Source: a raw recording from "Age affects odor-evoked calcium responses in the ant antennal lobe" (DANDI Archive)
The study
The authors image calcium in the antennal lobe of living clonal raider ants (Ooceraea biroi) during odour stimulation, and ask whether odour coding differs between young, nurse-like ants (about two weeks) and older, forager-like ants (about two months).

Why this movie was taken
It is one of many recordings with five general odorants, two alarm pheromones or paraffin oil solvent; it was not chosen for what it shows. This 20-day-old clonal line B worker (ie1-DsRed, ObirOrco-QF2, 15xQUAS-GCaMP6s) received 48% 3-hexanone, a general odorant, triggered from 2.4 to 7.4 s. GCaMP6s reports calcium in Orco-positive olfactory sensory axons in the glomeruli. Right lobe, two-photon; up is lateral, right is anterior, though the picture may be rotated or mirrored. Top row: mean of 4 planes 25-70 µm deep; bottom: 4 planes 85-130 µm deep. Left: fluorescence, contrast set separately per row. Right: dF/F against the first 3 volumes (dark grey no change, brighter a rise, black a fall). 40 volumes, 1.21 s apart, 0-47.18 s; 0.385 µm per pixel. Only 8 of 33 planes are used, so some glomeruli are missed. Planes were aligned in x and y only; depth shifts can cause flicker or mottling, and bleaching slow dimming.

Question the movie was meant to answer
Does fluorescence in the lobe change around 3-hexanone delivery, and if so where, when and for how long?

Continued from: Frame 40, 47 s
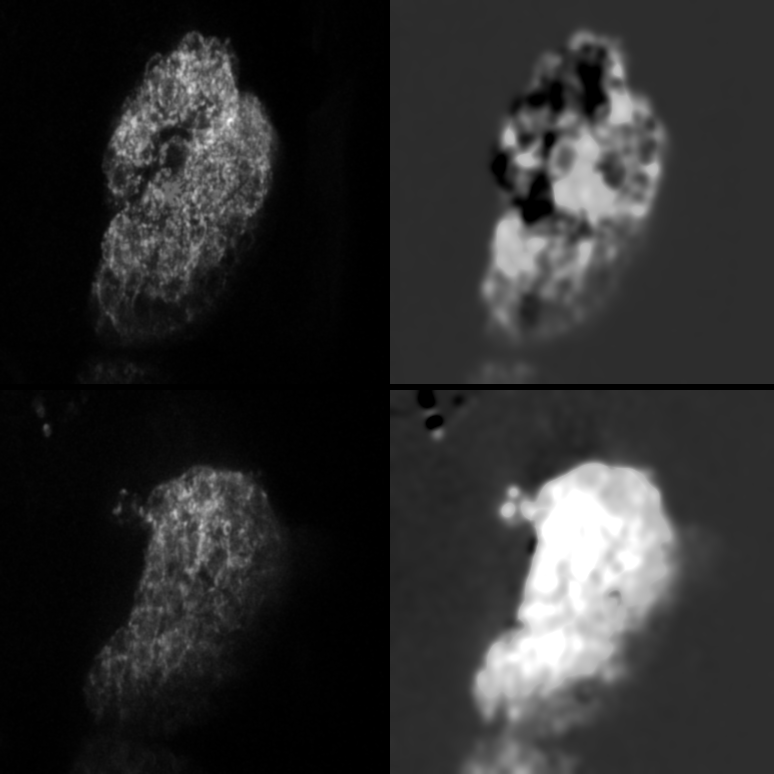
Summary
Orco-positive sensory axons carry spikes from the antenna into glomeruli, where calcium entry drives transmitter release; GCaMP6s reports that calcium. The terminals rested at 0 s. Deep axons began rising at about 3.6 s, roughly 1 s after odour onset, and the rise covered most of the deep neuropil by 4.8 s. Neuropil beyond the medial end, possibly the opposite lobe, rose at the same time. The signal kept growing after offset at 7.4 s. Shallow axons joined first in the medial half and last at the lateral end, mainly between 8.5 and 11 s, and calcium was nearly lobe-wide by 13 s. Mean fluorescence peaked at about 15-16 s, eight times rest in the deep planes and 2.6 times in the shallow ones. It held until about 20 s, then fell steadily; half the deep rise had gone by about 38 s, and deep axons were still about three times rest at 47 s. Lingering odour, continued drive or slow clearance could explain that tail. The compact glomerulus probably sits at the detector's ceiling, so it could not report a rise; its later darkening and the lateral cleft fit tissue displacement and bleaching better than inhibition.

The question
Largely answered for whether, where broadly and when; not for which glomeruli. Fluorescence clearly changes around 3-hexanone delivery. The 0 s frame gives the quiet reference; from 3.6-4.8 s the deep neuropil brightens, and by 11 s both depths are elevated. The 19 s frame shows the plateau, 25 s and 31 s the decline, and 47 s incomplete recovery. Solvent alone in the same ant gives no rise, only slow fading, whereas 3-hexanone gives a deep-weighted rise in a second trial in this ant and in two others, all starting at 4-5 s and peaking at about 11-16 s. That makes an odour cause likely. Which glomeruli 3-hexanone activates remains unanswered: neighbours merge, deep dF/F clips, depth shifts alter the sampled tissue, and most planes are missing.

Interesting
1. Recruitment ran from deep to shallow axons, and most shallow axons joined after the odour ended. The early pattern recurs in this ant's other 3-hexanone trial, where calcium barely rose in the shallow planes, so the most sensitive glomeruli may respond first and lingering concentrated odour may then recruit others. Arousal or abnormal spreading excitation is possible but less needed. I am fairly sure of the order, unsure of the cause. Dilutions, an odour sensor at the antenna and simultaneous antennal recordings would test it.

2. Terminals recovered unevenly and slowly: the deep central band and a shallow central patch stayed high to 47 s while anterior regions faded. This ant's other 3-hexanone trial returned to baseline by 47 s, so the long tail varies between trials in one animal. Odour dose reaching the antenna, drive or calcium clearance may differ. Confidence is moderate for deep tissue and lower for shallow, where displacement interferes. Unclipped volumes registered in depth, with a calcium-insensitive marker, would test it.

3. A cluster of small rounded profiles beside the deep posterior edge brightened from about 10 s and stayed high while the lobe waned. Similar clusters lie at the same place in the two other young ants, one of them already visible at rest, so this is probably real labelled anatomy, such as outlying glomeruli or axon varicosities. Whether calcium or a shift into view made it brighten is uncertain; full-depth imaging and post hoc anatomy would tell.

